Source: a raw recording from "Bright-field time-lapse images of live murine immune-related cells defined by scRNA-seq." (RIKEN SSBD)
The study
The depositors filmed single live mouse cells, then isolated each with an automated cell picker and assigned its type by single-cell RNA sequencing. One set covers three cell lines (T cell, leukemia, hematopoietic progenitor), apparently imaged as a mixture (inferred from the file name); another covers primary blood CD4+ T, CD8+ T and B cells.

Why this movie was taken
It is one of many recordings pairing a cell's appearance with its sequenced type, and was not chosen for any event. This cell was typed as the leukemia line. Greyscale bright field, one focal plane, Nikon Ti2-E inverted microscope, 20x objective; there is no fluorescent marker, and brightness is optical contrast that depends on focus. 30 frames, 1 min apart, 0 to 29 min. The single panel is a 32 x 32 µm crop, enlarged 4x (bicubic) to 0.08 µm per pixel, so fine detail is limited; contrast is fixed and no frames were dropped or averaged. The crop may be re-centred on the cell in each frame (inferred), so travel cannot be read from position. No treatment or control is recorded; medium, temperature and substrate are unknown.

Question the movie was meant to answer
What do the shape, surface and internal texture of this cell look like over 29 min, and do they change?

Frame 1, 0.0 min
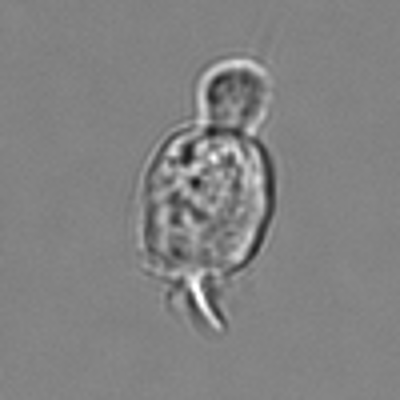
The leukemia cell, a mouse blood-lineage line typed by sequencing after filming, is a membrane-bound body whose shape reflects a balance: the actomyosin cortex beneath the membrane squeezes the cytoplasm, while membrane-cortex linkers and any adhesions hold the surface in place. In other blebbing cells, local weakening of that link lets pressure push out a rounded bleb, which grows a new cortex and retracts over a minute or two (PMC4632591); migrating leukocytes also carry a contractile tail, the uropod (PMC2808253). Without a marker, the movie tests only whether shape, surface and texture hold or change over 29 min.

The cell starts out far from a resting sphere. Its body, about 10 by 12 µm, bears a rounded lobe about 5 µm wide on a slightly narrowed neck, and a faint straight thread runs outward from the lobe's tip, as a retraction fibre would. The lobe may therefore be a tail, and the thin process about 5 µm long at the opposite end a fold or finger at the front. One frame cannot give direction, and a stable bleb, an early apoptotic bleb or a small attached neighbour also fit. The body holds coarse granules, probably vesicles and other organelles, while the lobe looks more uniform; the nucleus cannot be outlined. The smooth, continuous border argues against advanced fragmentation.

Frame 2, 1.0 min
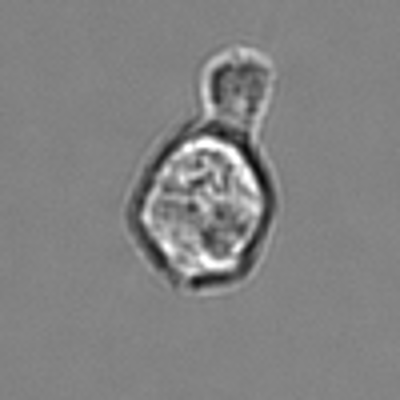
The leukemia cell moves body first and drags its lobe behind. Against the fixed background the body advances about 5.5 µm in this minute and the lobe about 5 µm, away from the thread at the lobe's tip. The thin process has gone, leaving a blunt end with a small corner. It had pointed along the path, and the body now covers the ground it reached over, so it was probably a fold or finger at the leading end that the advancing body absorbed, though it could have swung out of focus. The body changes from barrel-shaped to more angular, with shoulders sloping toward the lobe, as would happen if cortical tension were redistributed. The stronger rim may mean a rounder, taller cell, but a focus shift could produce it too.

The lobe is still about 5 µm wide, slightly longer and less bulbous. Its trailing place suggests a uropod-like tail, and the sloping junction modestly favours an extension of this cell over an attached neighbour. The granules are rearranged, suggesting moving organelles or a different optical slice. The unbroken border still gives no sign of fragmentation.

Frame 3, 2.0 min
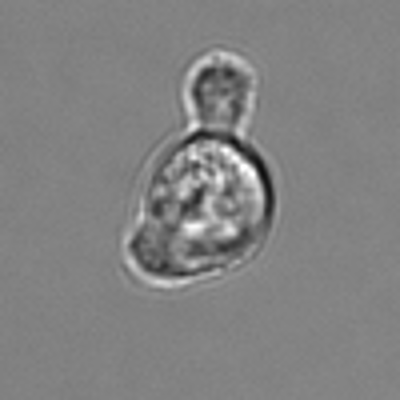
The leukemia cell keeps advancing and pushes out a second protrusion at its leading end. The body moves nearly 7 µm in this minute with the lobe directly behind, and the blunt corner at the front becomes a broad bulge about 5 µm across, reaching roughly 2 µm beyond the body. Probably the cortex weakened or detached locally and pressure drove cytoplasm outward as a bleb, though actin-driven spreading could also do this. Its few granules and bright edge resemble the lobe, suggesting that both are thinner than the body and largely free of big organelles. The body's thick dark rim fades on this side but persists opposite, so its profile is probably flattening there, although tilt or focus may contribute.

The lobe has barely shortened, so it is longer-lived than a typical bleb. Its junction is now more sharply necked, which weakens my earlier argument from the sloping shoulders against an attached neighbour. A protruding front and a trailing lobe, kept for two minutes, give the cell a clear polarity.

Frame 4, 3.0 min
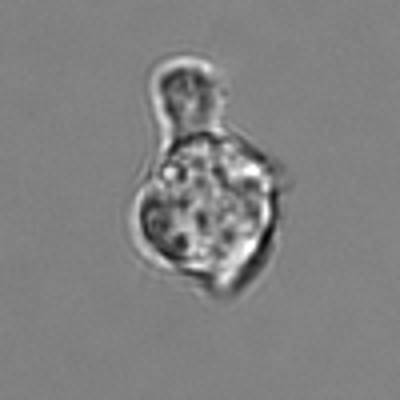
The leukemia cell reshapes its front while running on: the body advances about 8 µm and the lobe about 9 µm in this minute. The bulge broadens and rounds into the body's flank, while a blunt, pointed corner forms on the other side of the leading end. Probably actomyosin contraction drew the bulge in partway as pressure shifted the body contents; the corner could be a bleb, a fold or a point of attachment, and its blurred, dark edge may lie out of focus. The lobe now leans toward the bulge's side. The lobe and bulge have moved closer together around the margin, so turning of a rigid cell cannot explain the change.

The lobe persists at nearly its former length, slightly narrower, still trailing. Its edge now runs along the flank toward the bulge, again favouring a protrusion of this cell, although the body's dark rim still crosses its base and a neighbour is not excluded. Granules appear as more separate spots across the body, through organelle movement or a different optical slice. A faint fuzzy projection on the flank away from the bulge is too indistinct to identify.

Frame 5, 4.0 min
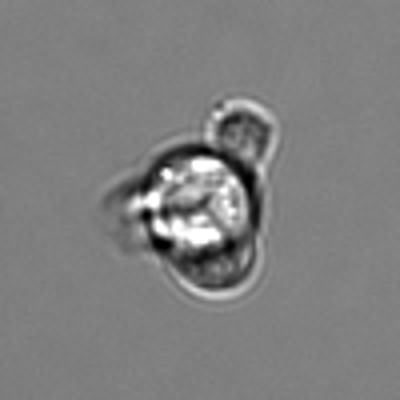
The leukemia cell contracts into a compact, nearly spherical body while still moving away from its trailing lobe's thread, about 8 µm in this minute. The main body narrows from about 11-12 to 9 µm, with a thick dark rim and a strongly bright interior. Probably cortical actomyosin contracts and the body rounds upward, becoming taller and bending light more. A focus shift could add to this, but the lobe's edge stays crisp, so defocus of the whole cell is unlikely.

Some of the displaced cytoplasm may fill the broad, smooth cap at the leading end, about 3 µm deep and nearly granule-free, like a large bleb pushed forward. Its link to the earlier corner or bulge is uncertain. A blurred projection on one flank probably lies outside the focal plane.

The lobe shortens from about 6 to 5 µm and sits elsewhere on the margin, through partial retraction, tilt or turning of the cell. The rim crossing its base leaves an attached neighbour possible. Rounding with blebs also occurs in early apoptosis, but fast directed travel argues against it and no fragments are visible.

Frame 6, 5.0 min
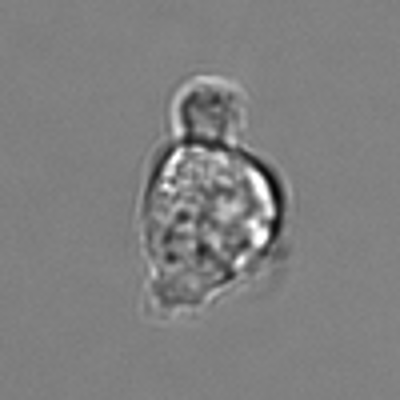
The leukemia cell relaxes from its compact state and stops advancing: the lobe shifts only about 2 µm in this minute, and no longer forward. The body widens from about 9 to 11 µm, its bright interior gives way to many separate granules, and the thick dark rim survives mainly on one flank. Probably cortical tension eased and the body flattened again; a focus shift may exaggerate the texture change but would not reshape the outline. Such quick reversal makes the 4 min rounding look like a passing contraction and weakens the apoptotic reading without excluding it.

The smooth cap at the front is replaced by a thinner, granule-poor skirt with an angular, ragged edge. This could be a bleb wrinkling as a new cortex pulls it in, or an actin-driven ruffle. The blurred flank projection is gone, and a faint smudge on the other flank cannot be identified.

The lobe persists at about 5 µm, with a rounded head on a neck near 3 µm wide. The dark boundary across its base still leaves its origin unresolved.

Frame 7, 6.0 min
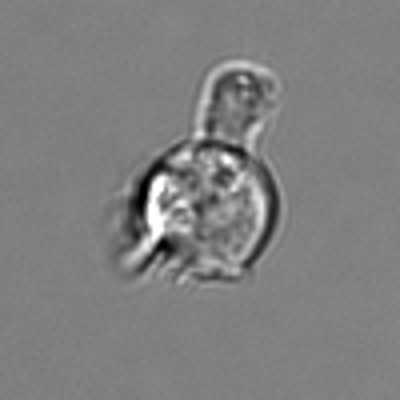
The leukemia cell rounds up again, pulling in most of the ragged skirt while extending the lobe at the opposite end. The main body shortens from about 13 µm, skirt included, to 11 µm, with little change in width, and the thick dark rim now follows both flanks. Probably cortical contraction draws the skirt in, leaving a blunt, flattened base. Rounding at 4 min, relaxation and renewed rounding suggest fluctuating tension, but one repeat is no rhythm.

The lobe lengthens from about 5 to 6 µm, bends, and gains an angular shoulder near its tip. Pressure from the contracting body could drive cytoplasm into it, which favours a protrusion of this cell; a motile attached neighbour could also stretch, and the dark boundary still crosses the base.

Beside the flattened base, the cell throws out a blurred, streaked projection about 3 µm long, perhaps a membrane fold, ruffle or tether rising out of the focal plane. No separated fragments are visible.

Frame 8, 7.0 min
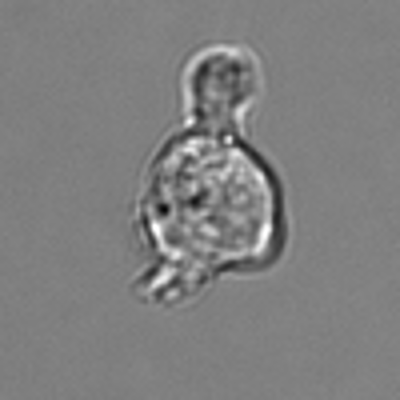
The leukemia cell gathers its blurred projection into a sharper, folded process while its body partly relaxes. The process is about 3 µm long and 5 µm wide, with streaks resembling membrane folds, which favours a ruffle or wrinkled, retracting bleb over a thin tether. It may simply have settled into the focal plane. On the nearby flank the thick dark rim and bright inner band fade, and granules look more evenly spread, probably because that side has flattened. Across the base, a smooth, granule-free bulge about 1-2 µm deep replaces the flat edge, perhaps a shallow bleb pushed out where the cortex is weak.

The lobe keeps its length of about 6-7 µm, but its head rounds up, the angular shoulder disappears and the neck narrows from about 4 to 3 µm. The dark boundary across the neck now looks partly interrupted, modestly favouring cytoplasm continuous with the body, though an attached neighbour remains possible. No fragments have separated.

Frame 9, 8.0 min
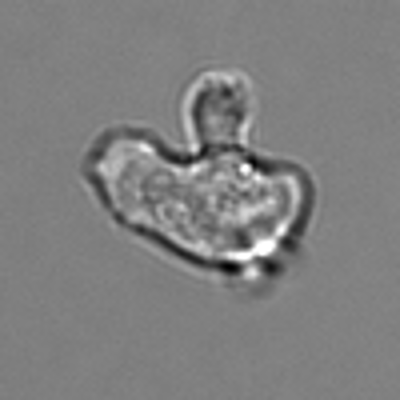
The leukemia cell makes its largest shape change so far, driving a broad arm out of the flank that flattened at 7 min. The main body goes from nearly round, about 12 by 11 µm, to a bean about 19 by 8 µm. A bright granule stays beside the lobe's base on the same side, so simple turning is unlikely to explain this. Probably the cortex yielded on that flank while contraction elsewhere pushed cytoplasm into it. Granules enter much of the arm, leaving only its tip clearer, and its thick dark rim resembles the body's. That suggests bulk cytoplasmic flow rather than a thin ruffle, though actin-driven extension could contribute.

The folded process is gone from its former place, perhaps absorbed into the arm. Blurred spots mark the margin opposite the lobe near the body's other end, possibly folds outside the focal plane.

The lobe shortens slightly, to about 6 µm, and loses its narrow neck. The dark boundary again spans its base, weakening the 7 min hint of continuous cytoplasm.

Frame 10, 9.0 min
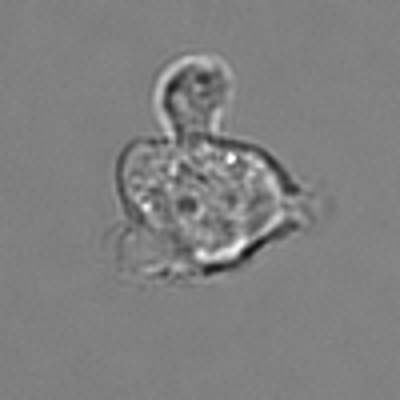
The leukemia cell takes back the broad arm within a minute, and its body goes from a bean of about 19 by 8 µm to a wider form of about 14 by 11 µm. The bright granule beside the lobe's base marks the same side as before, so the arm was withdrawn rather than turned out of view. Probably a cortex re-formed around the arm and contracted, returning cytoplasm to the body.

Below the former arm, the cell spreads a faint, granule-free skirt about 4-5 µm across, with an angular edge. Its low contrast and sharp corners suggest a thin actin-supported sheet more than a pressurised bleb. On the opposite flank the rim tapers into a streaked process about 3 µm long, perhaps folds or a retraction tether. Separate granules and a thinner rim suggest that the body has flattened, though focus may contribute.

The lobe lengthens to nearly 7 µm and regains its narrow neck. The boundary across its base is fainter and broken, again modestly favouring continuous cytoplasm.

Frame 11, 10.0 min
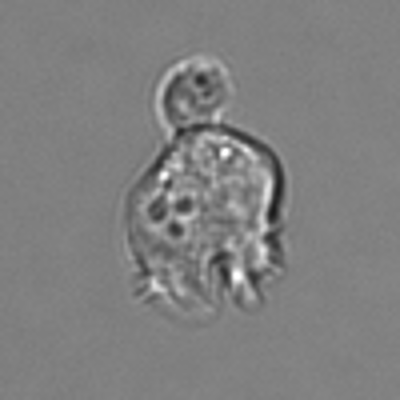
The leukemia cell spreads and ruffles the end opposite its lobe, where the skirt had begun to form. Its body lengthens from about 11 to 15-16 µm along the lobe axis and narrows from about 14 to 12 µm. That end now carries a faint, curved sheet edge, a deep fold with a short finger beside it, and spiky creases at both corners. Probably actin-driven ruffling extends and folds the thin sheet, though partial withdrawal could also wrinkle it. The ruffles form where the front was during the first four minutes, but the lobe moves only about 2 µm here, so the cell explores without advancing. The thick dark rim survives mainly near the lobe and down one flank, so the other flank has probably flattened.

Three dark, round bodies about 1-1.5 µm wide stand out on the flattened side, where one was clear before. They could be vacuoles or macropinosomes, which ruffling immune cells can form (PMC9630563), but a new optical slice may simply have revealed them.

The lobe shortens to 5-6 µm and its neck almost disappears. The boundary across its base is continuous again, probably because the taller body overlaps the neck; this does not separate a tail from a neighbour.

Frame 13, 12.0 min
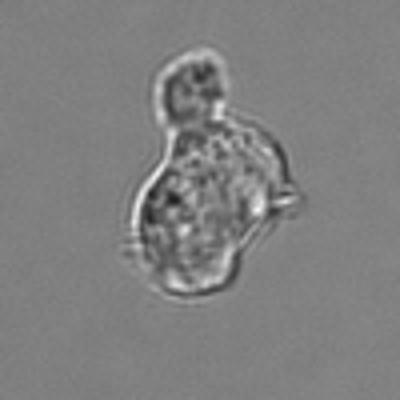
The leukemia cell first sends its contents sideways, then gathers them and moves off again. At 11 min it pulls in the ruffled end and widens across the lobe axis to about 17 by 8 µm, almost without travelling. One flank bears a granule-poor crescent with an arc inside it, perhaps a bleb pushed past the old cortex, though the arc could be an optical fringe. By 12 min the body is again about 14 by 12 µm and the whole cell has moved about 7 µm away from that crescent, ending several nearly stationary minutes. A spike about 2 µm long and a straight, taut edge on the side it left probably mark folded or tethered membrane behind the retracting flank.

The lobe stretches to about 7 µm at 11 min, when granular texture runs through its open neck with no boundary; it then shortens to about 6 µm. One flank's border still runs smoothly into it, and it follows the body. The lobe is probably this cell's own protrusion.

The dark bodies stay on the same side but become fewer and less distinct, so vacuoles remain plausible; fusion and focus cannot be separated.

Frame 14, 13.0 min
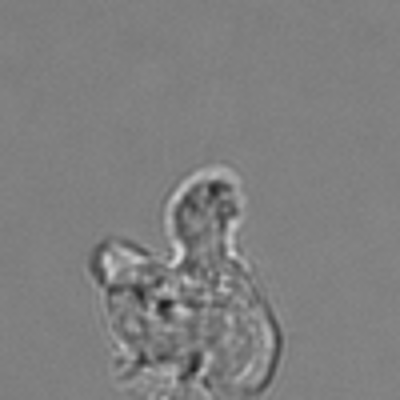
The leukemia cell bulges on both flanks within a minute while its lobe stretches out again. The flank that ran smoothly into the lobe now throws out a rounded, nearly granule-free shoulder about 4 µm across. A dark line crosses its base, perhaps the old cortex left behind as pressure pushed out a bleb, though it could be a fold. The opposite flank has lost its spike and taut edge; it is smoothly rounded, with a granule-poor margin and faint inner arcs like those of the 11 min crescent. Probably pressure has unfolded the membrane stored there.

The lobe lengthens from about 6 to nearly 8 µm. Granular, lengthwise-streaked texture runs through its open neck without a boundary, as at 11 min, strengthening the case that it belongs to this cell.

The far end looks creased and thin, probably ruffling, but it leaves the crop, so total length is unknown. One dark body persists on its former side, consistent with a stable vacuole.

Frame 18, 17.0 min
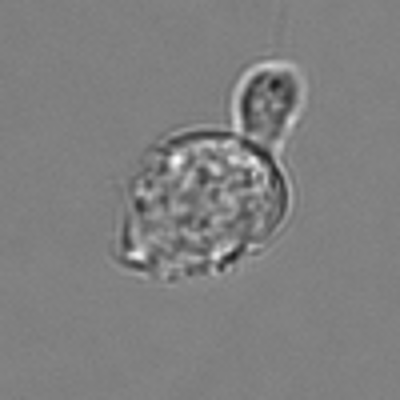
The leukemia cell travels about 16 µm in four minutes while completing at least one full bleb cycle, body leading and lobe behind. The shoulder from 13 min pinches into a rounded knob about 4 µm across at 14 min and is gone at 15 min, when the body is compact with coarse folds along that flank. By 16 min the same side balloons into a smooth, granule-free pocket 4-5 µm deep, its granules held behind the old edge; by 17 min the pocket has gone and granules fill an oval body about 13 by 11 µm. Probably pressure detaches membrane from cortex, then new actomyosin pulls it back, leaving creases like the folded far corner.

The lobe behaves differently: it stays 6-8 µm long, with a dark inner spot near its tip in every frame. The thread from that tip, faintly present since the start, is clear at 17 min and points back along the path, as a retraction fibre would. Trailing during travel, with blebbing and ruffling confined to the body, makes a uropod-like tail the best reading. The dark rim again crosses its base, probably through overlap. No fragments have separated.

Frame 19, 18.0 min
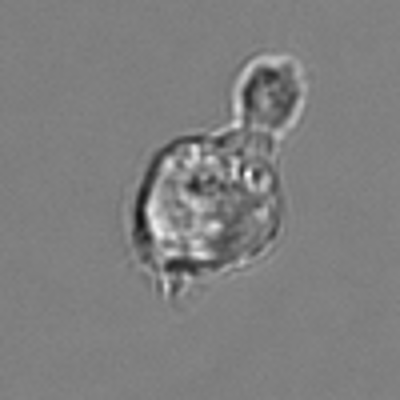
The leukemia cell shifts its contraction from one flank to the other as it moves on about 4 µm with the lobe trailing. The creased, thin flank of 17 min draws in to a smooth arc with a thick dark rim and bright inner band, while the rim beside the lobe thins and that side becomes more evenly textured. Probably cortical tension rose on the first flank, making it steeper, and relaxed near the lobe; tilt could contribute. The folded far corner shrinks to a blurred, pronged process about 2 µm long, probably membrane gathered into folds or fingers at the front.

The lobe stays about 6 µm long, but its tip becomes dented and its dark spot less distinct. Its neck now widens into a pale, streaked, granule-poor zone of the body, and the thick rim no longer crosses it, supporting overlap as the explanation at 17 min. A faint line still spans the neck. The thread from the tip is too weak to follow with confidence in this frame. Near the base, a ring about 2 µm wide may be a vacuole.

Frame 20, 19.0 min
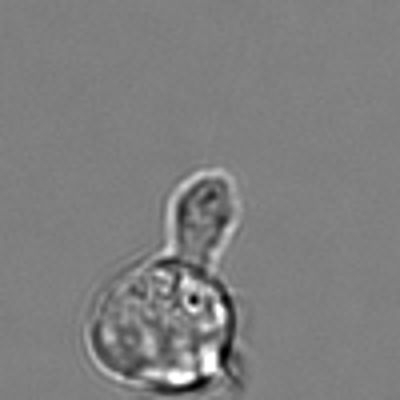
The leukemia cell reverses its contraction pattern within a minute while making a fast step. The flank away from the lobe loses its thick rim and fills out into a smooth, low-contrast margin, while the flank nearest the lobe gains a dark rim and bright inner band. Probably cortical tension fell on one side and rose on the other, shifting cytoplasm across a body that stays about 12 by 11 µm. The pronged process is gone, and short streaks appear at the far end of the newly contracted flank, possibly membrane folded there.

The lobe stretches from about 6 to 7.5 µm, its dented tip smooths, and its dark spot is clear again. The cell moves 7-8 µm against the fixed background, body leading and lobe trailing, and the thread stretches about 11 µm behind the lobe. This fits a uropod drawing out a retraction fibre during fast amoeboid migration.

The ring keeps its place beside the lobe's base, now sharply dark-centred, strengthening the vacuole reading and making a simple roll of the cell unlikely.

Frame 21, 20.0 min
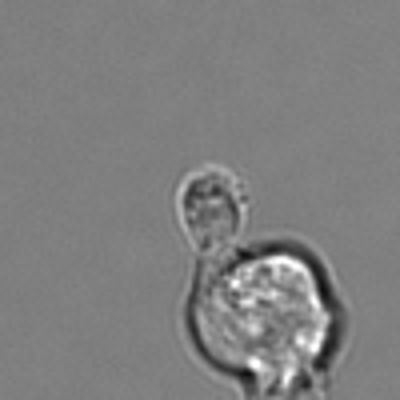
The leukemia cell stops its run and turns back. Relative to the lobe, the body swings about 7 µm from one side to the other within a minute. The lobe is not fixed: its head, with the dark spot near the tip, moves nearly 7 µm back toward where it came from, and the body moves about 12 µm sideways and back. Perhaps protrusion restarted on another side and steered the cell around; recoil of the trailing thread or medium flow could also pull or push it back. Turning around a stuck tail does not fit, because the tail itself travels.

The body stays about 12 µm wide but gains a thick dark rim and bright inner band on its outer flank, fitting renewed contraction and rounding. Its far end gathers into several prongs, probably folds or ruffles, that leave the crop.

The lobe shortens slightly, to about 7 µm, and rounds up. Its outer edge runs into a granule-poor strip along the body, supporting continuity despite a pinched neck. The ring is no longer recognisable, so its persistence as a vacuole is unproven.

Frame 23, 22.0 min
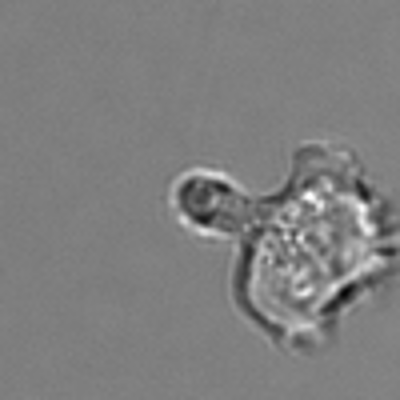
The leukemia cell continues its turn for two more minutes, slowing as it goes. The body moves about 9 µm in the first minute and 3-4 µm in the second, mostly back toward ground it had crossed and to one side. The lobe's head follows the retreat by about 4.5 µm and then little more than 1 µm, while the lobe's axis rotates by about 40°, so the lobe ends up beside the old track rather than behind it. The prongs and later bulges on the body suggest that the cell is setting up a new front, although flow or recoil of the thread could contribute.

The body also cycles its tension. At 21 min its thick rim and bright band give way to a thin border with granules spread through it and a smooth, granule-poor corner, so it has probably flattened. By 22 min the corner has shrunk to a blurred knob beside a straight, taut edge, probably membrane gathered by contraction. Beside the lobe, a clear, blunt bulge about 5 µm wide has appeared, likely a bleb or ruffle.

The lobe stays near 7 µm; its narrow neck at 21 min opens by 22 min, with texture running into the body, again supporting continuity. The tip's dark spot now resembles a ring, perhaps a vesicle.

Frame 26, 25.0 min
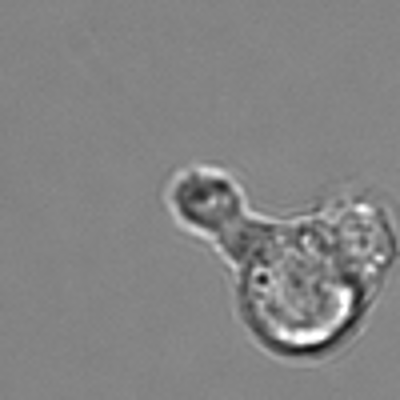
The leukemia cell sets off in a new direction, roughly at right angles to its first run, while its body divides into two unequally tensed regions. It still drifts about 3 µm backward to 23 min, then moves about 15 µm in the next two minutes with the body ahead of the lobe. At 23 min the clear bulge has filled with bright granules, the knob and taut edge are gone, and the far region bears a very thick rim. By 24 min that rim has given way to folds at the leading end, while a clear, pointed corner draws out of the other region. By 25 min this corner has become a smooth, strongly rimmed dome, with a thin-edged granular pocket beyond an indentation like the one at 23 min. Probably contraction passed from one region to the other, pushing cytoplasm across. The indentation suggests local cortical constriction or adhesion, but not division.

The lobe is dragged along, and its neck stretches. By 25 min a thread about 13 µm long with a small bead extends from its tip in line with the lobe's axis, again as a retraction fibre would. Texture through the neck supports continuity. A dark-centred ring reappears beside its base, perhaps the earlier vacuole.

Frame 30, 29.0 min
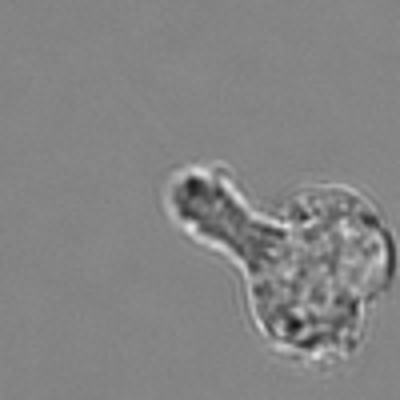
The leukemia cell remodels its whole body every minute, first almost on the spot and then on the move. The 25 min dome is gone at 26 min: a smooth bulge swells near the lobe, prongs jut from the side, and the far end tapers to a bright-edged point. At 27 min the body splays into a rounded knob, a blunt arm and a folded process; the cell has moved only 2-3 µm in these two minutes. These merge into a broad granular mass at 28 min, then draw in to about 12 by 14 µm, creased at the far end, as the cell advances another 8 µm. Probably blebbing, ruffling and contraction alternate, and advance resumes once protrusion favours one end. The two-region split at 25 min was thus transient.

The lobe stays about 8 µm long and trails, with the thread drawn straight out behind its tip, supporting a uropod with a retraction fibre. Its neck widens, with streaks running into the body, supporting continuity. A small loop on its head may be a bleb.

The dark-centred ring can be followed through 28 min, and probably to 29, as it moves deeper into the body, supporting a vacuole carried by cytoplasmic flow. With no fragments shed, sustained motility fits better than apoptosis, though viability was not tested.

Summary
The leukemia cell behaves as a motile, contractile sac of cytoplasm with one stable tail-like lobe. Probably an actomyosin cortex pressurises the body: where it yields, blebs or arms swell, and where it contracts, they retract and membrane folds. Actin-driven ruffling probably adds thin sheets. Against the fixed background the cell ran body first at about 7 µm/min from 0 to 4 min, nearly stalled from 5 to 11 min while it threw out a broad arm (8 min) and ruffled (10 min), and ran about 35 µm from 11 to 19 min, with one flank swelling and retracting repeatedly between 13 and 17 min. It then turned back by about 14 µm to 23 min, left in a new direction, paused from 25 to 27 min and moved on.

The lobe persisted throughout, varying between about 5 and 8 µm. It trailed in every forward run, with a thin thread behind its tip visible from the first frame, and its open neck at 11, 13 and 29 min supports a protrusion of this cell, probably a uropod. It was not anchored: from 19 to 29 min it looks fixed only because the crop is centred on it. Remodelling continued to 29 min without visible fragmentation.

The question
The movie answers this clearly for shape and surface, and partly for texture. The cell is a granular body of roughly 9-14 µm in its compact states with one persistent lobe, and its outline changes every minute or so: compact at 4 min, bean-shaped at 8, ruffled at 10, indented at 23 and 25 and broadly joined to its lobe at 29. Its surface alternates between smooth, strongly rimmed arcs and creases, prongs or clear bulges (5, 10, 18 min).

Granules, dark bodies and rings also rearrange, but one focal plane cannot separate organelle movement from refocusing, and the nucleus is never clearly outlined. Travel can be estimated from the background texture, although no second object in view excludes flow. One other cell of this line also travels with a small knob behind and ruffles ahead, but another stays round and still, so the behaviour is not universal in the line.

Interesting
1. The lobe outlasts every other protrusion and trails during 0-4, 11-19 and 23-29 min with a thread behind it. It could be a uropod drawing out a retraction fibre. I am confident that it belongs to this cell and fairly confident that it is its rear. Ezrin and CD44 labelling with uncropped tracking would test this. The retreat at 19-23 min could be a new front, recoil of the thread or flow; cutting the thread, or filming with beads to show flow, would separate these.

2. The thick rim repeatedly moves between flanks, as at 18-19 min, while clear pockets come and go. This could mean that cortical tension shifts locally, although height and focus also alter the rim. I am moderately confident. In T cells, stronger RhoA/ROCK signalling favours bleb-based movement with frequent turning (PMC2808253). Myosin and membrane reporters filmed every few seconds, with blebbistatin against Arp2/3 inhibition, could separate blebs from ruffles.

3. Dark, round bodies stand out during ruffling at 10 min, and a dark-centred ring is seen at 18-19 min and again from 25 min, moving deeper into the body to 28 min. They could be macropinosomes, a nutrient route in some tumour cells (PMC6265907). Confidence is low. Fluorescent dextran uptake with z-stacks would test it.

